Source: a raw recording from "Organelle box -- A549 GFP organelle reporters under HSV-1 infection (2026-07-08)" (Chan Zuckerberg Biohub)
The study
Live A549 human lung adenocarcinoma cells, each well carrying one GFP-tagged organelle marker (SEC61B, TOMM20, TOMM70, PEX3 or ATP1B3), were left uninfected or given mCherry-tagged herpes simplex virus 1 (HSV-1) at MOI 3 and imaged by spinning-disk confocal.

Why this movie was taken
It is one of 32 infected fields (wells B4, C4) filmed with the PEX3 marker, alongside 18 uninfected control fields (wells A4, D4); it was not chosen for what it shows. Four panels show one field. Top left: GFP-PEX3, marking peroxisomes, a maximum projection that may not span the cells' whole depth. Top right: label-free phase reconstructed from brightfield, one plane. Bottom left: the virus's mCherry, which fills infected cells, one plane. Bottom right: Hoechst (DNA), one plane. There are 7 frames, at 0, 3, 6, 9, 12, 15 and 18 h after virus was added; cells can move, divide or detach unseen between frames. Scale 0.351 µm per pixel. Contrast is fixed, fluorescence is shown with gamma 0.7 and the brightest parts can saturate. Bleaching, drift and focus are uncorrected. Fields of one well may overlap.

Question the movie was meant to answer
Do peroxisome distribution and signal, cell shape, nuclei and viral mCherry change over 18 h after virus is added, and if so when and in which cells?

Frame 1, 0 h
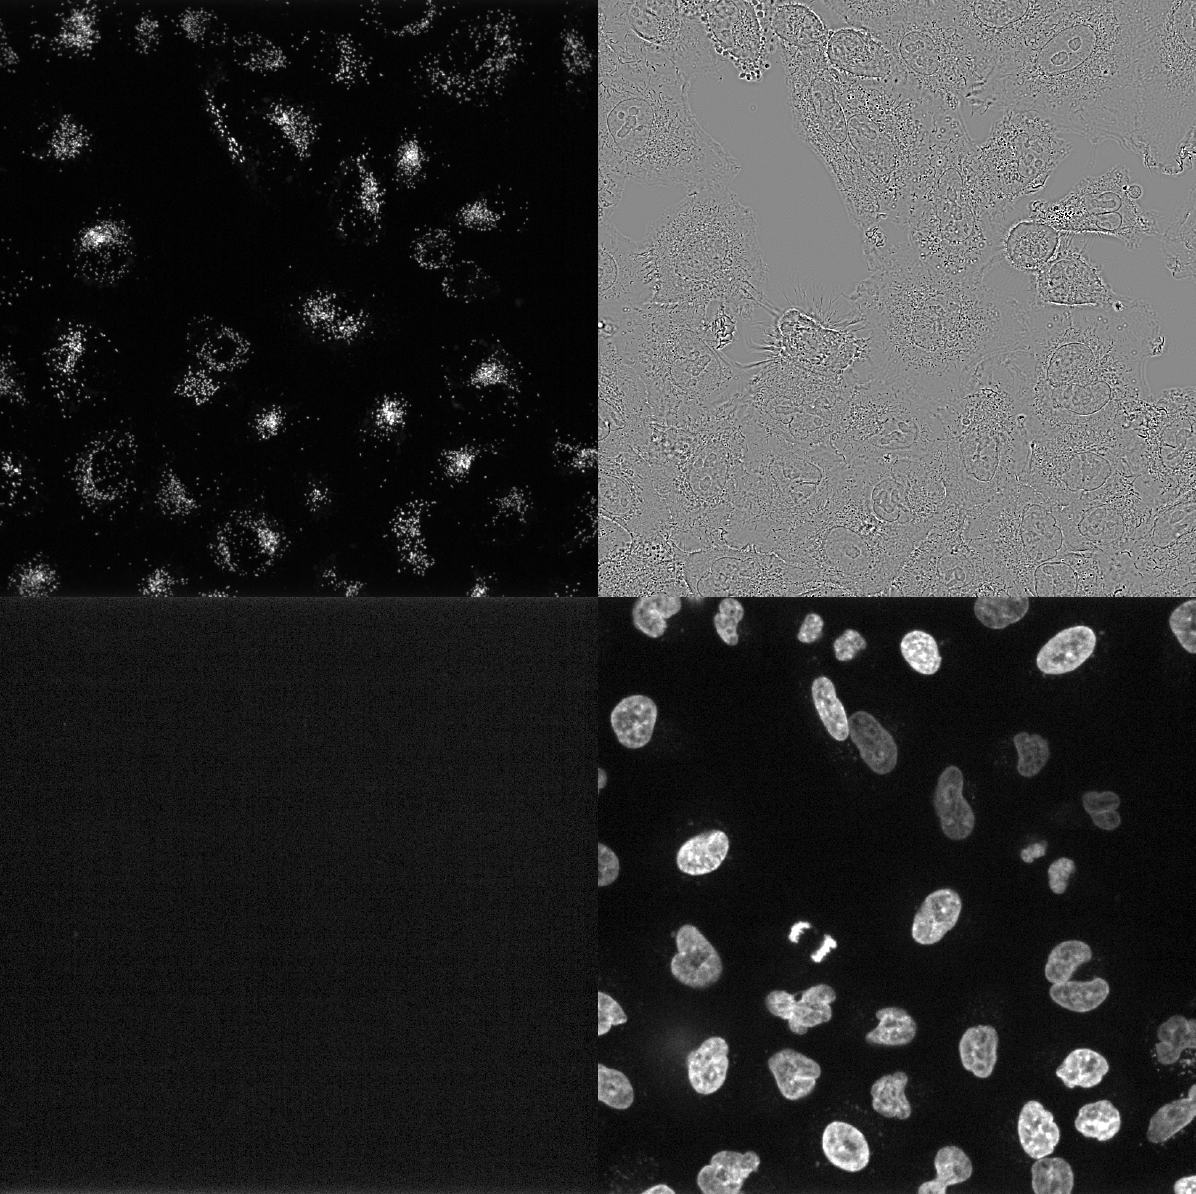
These A549 lung epithelial cells are at the starting point of infection, with no detectable viral mCherry and a growing, mostly flat and adherent population. Their peroxisomes oxidise very-long-chain fatty acids, help make plasmalogens, handle hydrogen peroxide and carry some of the antiviral adaptor MAVS. PEX3 sits in their membrane and docks PEX19, which delivers new membrane proteins. The GFP tag resolves them as separate puncta, crowded beside the nucleus in many cells and spread around it in others, so layout already varies before any viral effect; peroxisomes move along microtubules, which probably shapes these patterns.

In other work, HSV-1 capsids travel along microtubules to the nucleus, where viral genes are expressed in sequence and DNA replication displaces host chromatin, while cells often round up; HSV-1 has also been reported to increase peroxisome numbers. At MOI 3, random delivery would give about 95% of cells at least one infectious unit, though expression need not be synchronous.

Most nuclei are in interphase with textured chromatin and visible nucleoli, and several are lobed, so irregular nuclei cannot later be blamed on virus alone. One cell is in anaphase, its two chromosome sets separated and its rounded body held by retraction fibres, so rounding here reflects division.

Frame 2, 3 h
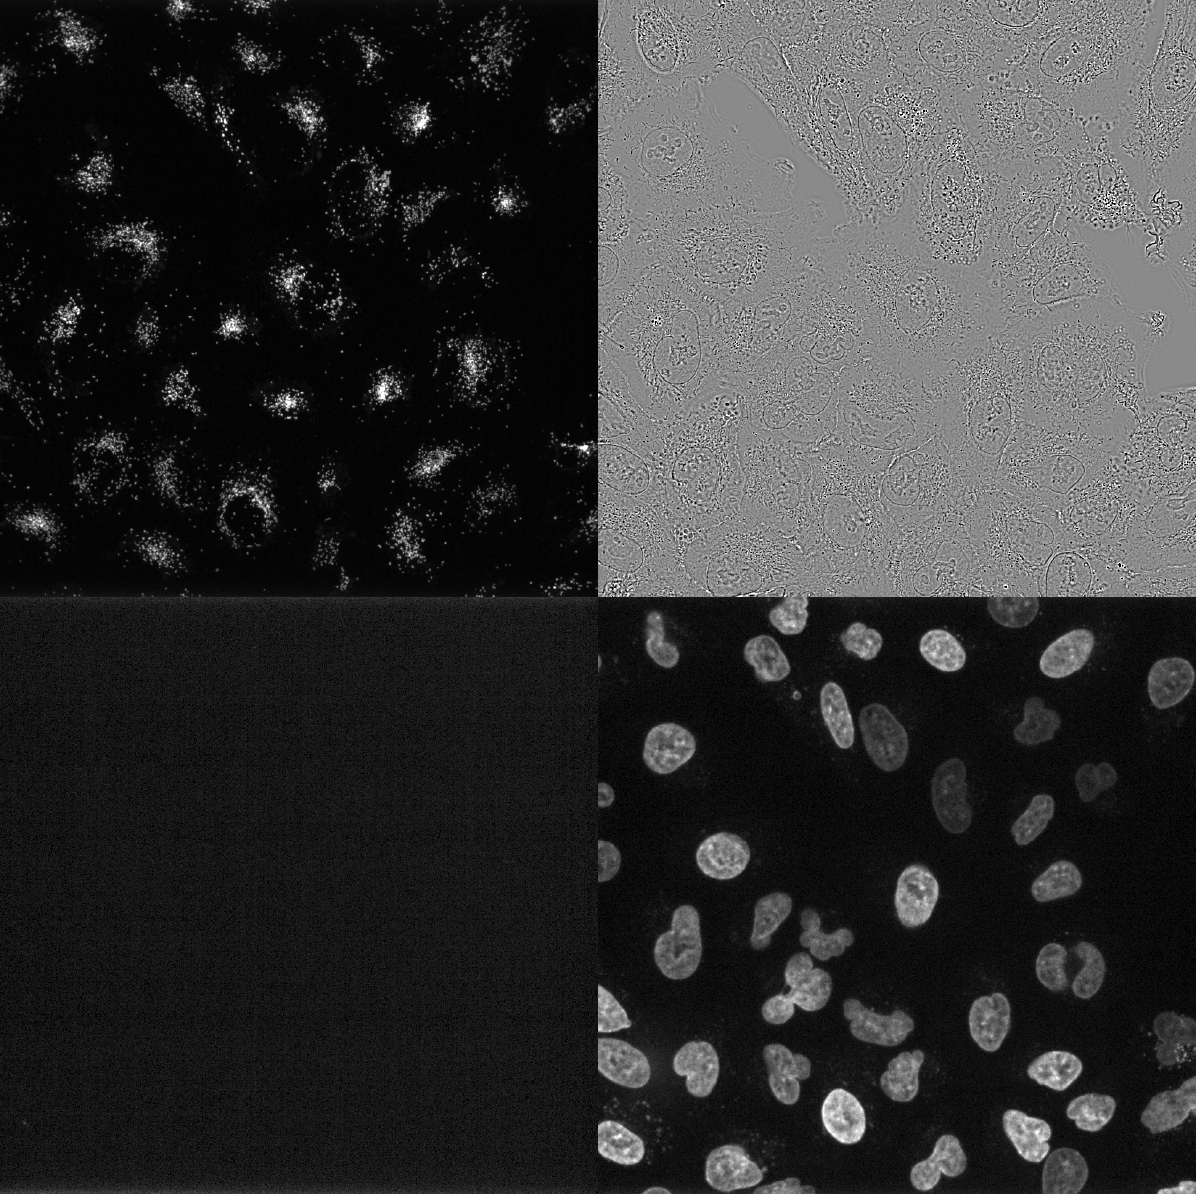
The cells are still growing and spreading, with no sign yet that the virus has taken over. The anaphase cell has probably finished dividing: two interphase nuclei, one oval and one lobed, now lie where its chromosomes were separating. Each apparent daughter has peroxisomes, one a loose group and the other a tight cluster, so the organelles scattered around the chromosomes at 0 h were shared out. Two pairs of small nuclei in compact cells, probably recent sisters, have enlarged as their cells flattened, as expected in early G1. Spreading and migration have narrowed the open gaps.

Elsewhere peroxisomes rearrange without a common direction; one cell now rings its nucleus with them while others keep compact clusters. Viral mCherry remains undetectable, but entry and early gene expression could precede visible reporter, depending on its promoter and maturation. Nuclei keep textured chromatin; their broadly lower Hoechst signal could be bleaching or dye loss, so it is not evidence of viral chromatin change.

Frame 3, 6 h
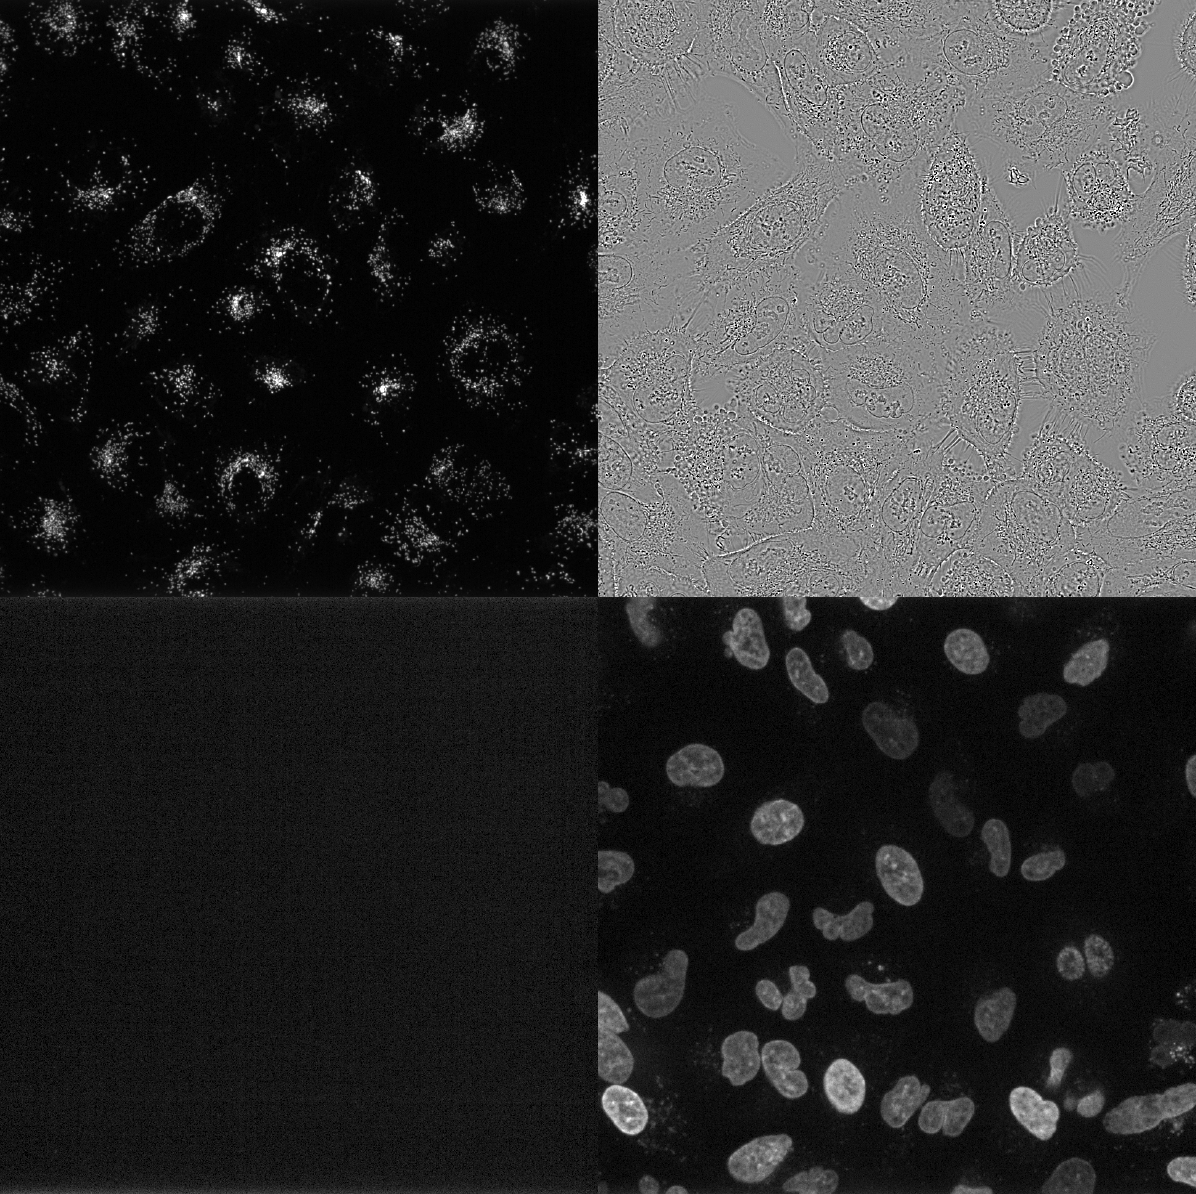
Some cells are now pulling in, reversing part of the earlier spreading. Several are narrower and coarsely granular, with retraction fibres still anchoring them to neighbours and substrate, and gaps have reopened between them. One once-flat cell near the top edge has a blebbed margin, a smaller nucleus and more tightly gathered peroxisomes. Detachment and actomyosin tension probably drive this; in neuroblastoma cells, HSV-1 raises F-actin by 6 h (PMC13431605). In three uninfected fields of this experiment gaps kept closing over these hours, so early HSV-1 cytopathic effect is the likeliest cause overall, though stress or motility may act in single cells. Viral mCherry is at most a trace, barely above background in one rounded cell cut off at the right edge.

Peroxisomes do not respond uniformly. Two cells elsewhere now spread them around the nucleus, while a contracted granular cell has drawn its broad ring into a tighter group. In one cell with two closely paired nuclei, peroxisomes have moved from a central mass into a ring around both, as the nuclei shrank and their chromatin became speckled. Viral remodelling or early condensation could explain that chromatin. Most other nuclei look interphase, but Hoechst has fallen to about half its starting level, further than in the uninfected fields, so bleaching alone is a poor explanation; chromatin change or lifting out of the plane may add to it.

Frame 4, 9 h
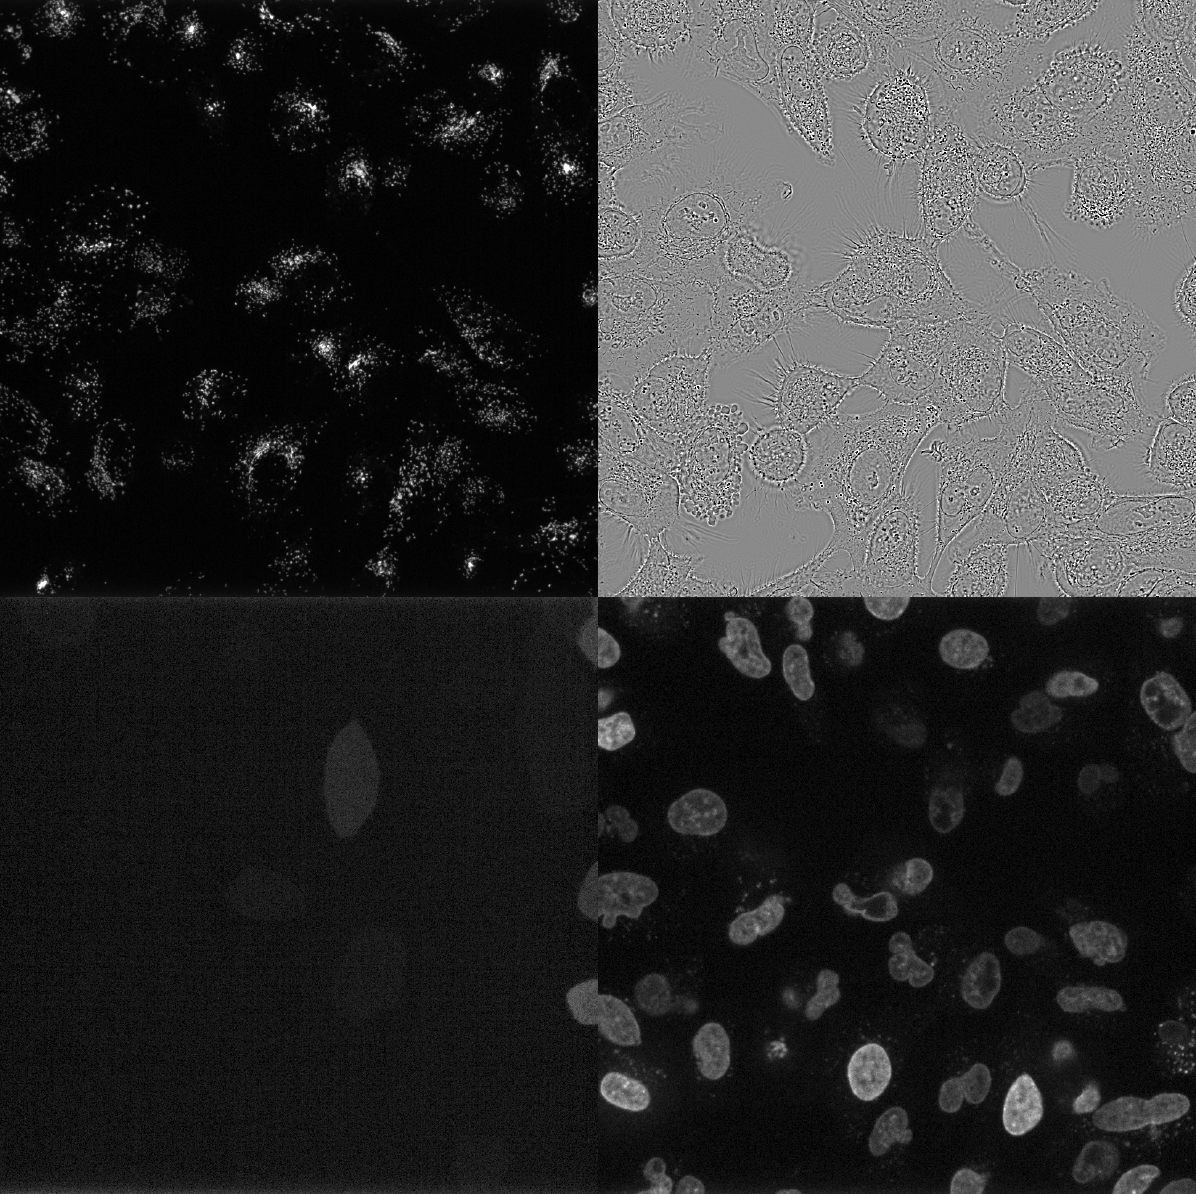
HSV-1 gene expression is now clearly visible, in about ten cells. Rounded cells at the right edge are brightest, one spindle-shaped cell is filled, and signal is much fainter in two cells nearer the field's centre, in the large flat upper right-hand sheet and in a few others. Despite the high MOI, onset is staggered; in Vero cells at MOI 5, onset also varied by more than 3 h (PMC5671993).

In the spindle cell, both fainter central cells and one nucleus of the flat sheet, Hoechst-stained chromatin now rims a darker nuclear interior. Viral replication compartments probably grow there and push host chromatin to the envelope, though DNA is not identified as viral here. The spindle cell's peroxisomes crowd into a bright cluster; many mCherry-negative cells cluster theirs too, so this is not yet a viral signature.

Retraction has spread and the open area has more than doubled, while uninfected fields stayed covered or kept closing their gaps. Retraction fibres fringe cells without detectable mCherry, so contraction probably precedes visible reporter. The flat sheet, however, is positive without rounding. One rounded cell's nucleus has blurred, probably lifted out of the imaging plane.

The speckled paired nuclei probably were condensing for mitosis: two elongated neighbours, each with an interphase nucleus and dispersed peroxisomes, now lie there.

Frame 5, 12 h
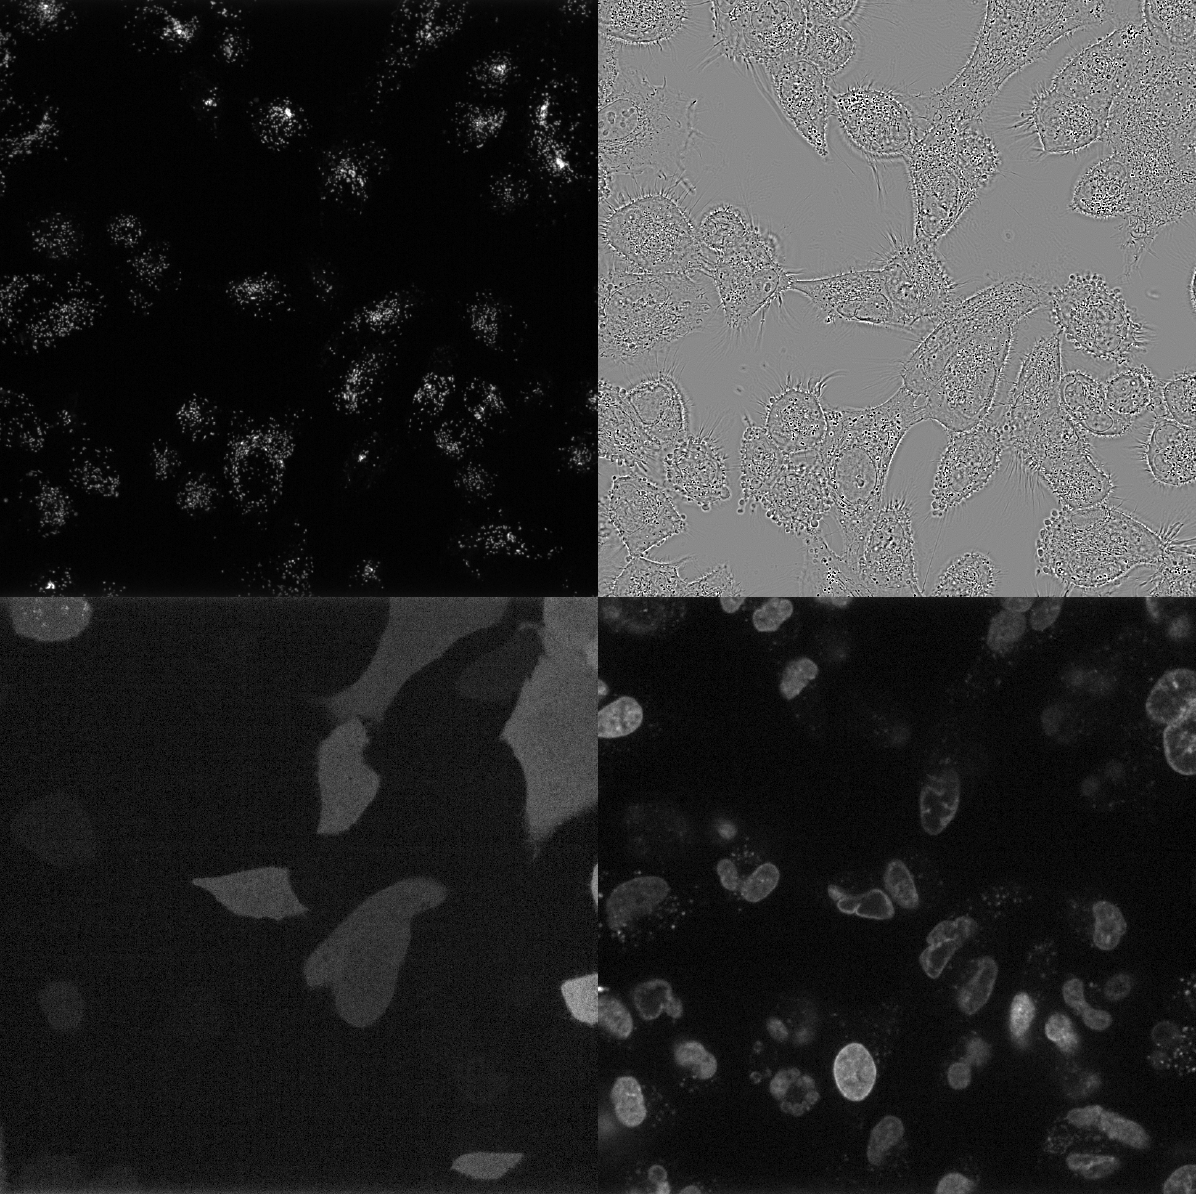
HSV-1 gene expression has spread and strengthened. Both faint central cells, the former spindle cell and the once-faint right-hand sheet hold much more mCherry, and it now fills a long cell near the top and several scattered cells. The staggered onset fits uneven entry or early expression; new spread cannot be excluded. Two nuclei lie within one nearly continuous central signal, but abutting cells could look the same as fusion.

Host chromatin is being displaced further: the former spindle cell's nucleus shows thin bands around dark spaces, and the central-left one is a nearly hollow rim. A faintly mCherry-positive cell at left has the same rim, so remodelling can be advanced while reporter is weak.

PEX3 signal falls most steeply now: the field's total drops by about 30% and bright clusters halve in number, while uninfected fields change little. Bleaching alone therefore does not explain it; lost PEX3, dispersed peroxisomes or rounding beyond the projection could. Peroxisomes have loosened from bright clusters in the former spindle and central cells, yet stay clustered in the mCherry-positive right-hand sheet, so layout is not uniform.

Contraction and blebbing continue in some cells without detectable mCherry, and gaps now take about a quarter of the field. One mCherry-negative cell keeps a large textured nucleus encircled by peroxisomes.

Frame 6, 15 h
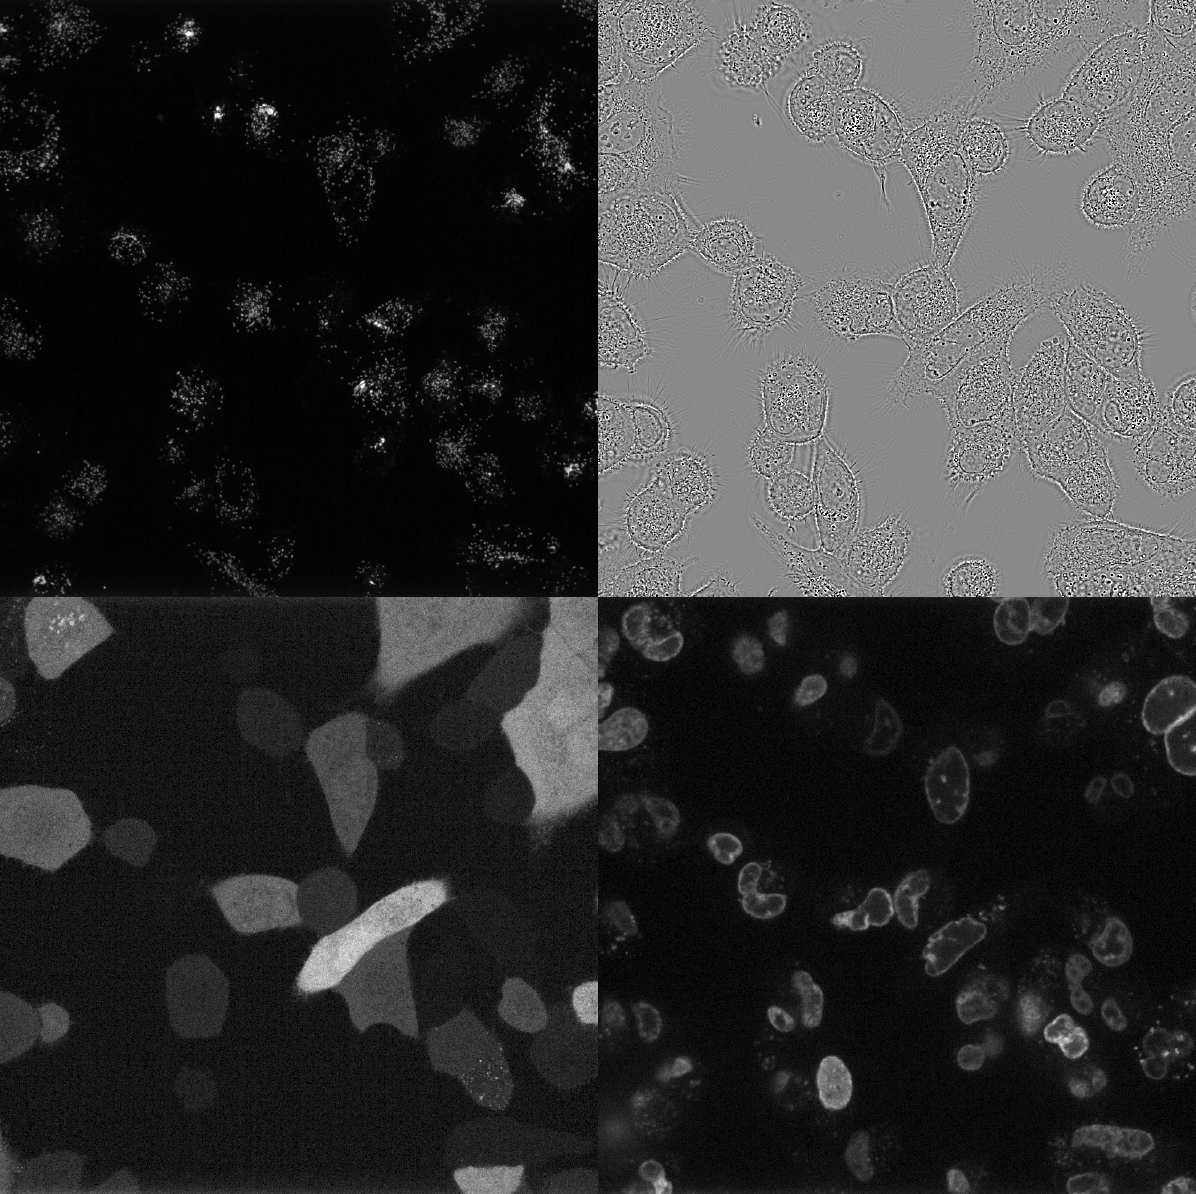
HSV-1 gene expression now reaches most cells, though at very different levels. Several compact cells that had no detectable mCherry at 12 h are now faintly positive, including a rounded one near the top. With uninfected fields fully spread, this supports contraction as an early viral effect that can precede visible reporter. Late entry, slow expression or secondary spread could each explain the newcomers.

The central mCherry signal has split into an elongated cell, about seven times brighter than at 12 h, against a neighbour that only doubled, with a sharp border. The 12 h continuity was therefore probably abutting cells rather than fusion.

Chromatin rims around dark interiors are now widespread. The upper-central cell's nucleus is mostly hollow with a few bright clumps left, and its section has grown from about 265 to 480 µm², as expected if replication compartments fill it; Vero nuclei also enlarge by 12 h of infection (PMC6832731).

Peroxisomes have spread through that cell's cytoplasm, yet in a faintly positive rounded cell beside the right-hand sheet they have gathered into a tight cluster. Infected cells therefore share no single layout. The mCherry-negative cell with the textured nucleus is no longer untouched: it has narrowed to a slim strip, and its peroxisome ring is smaller and sparser.

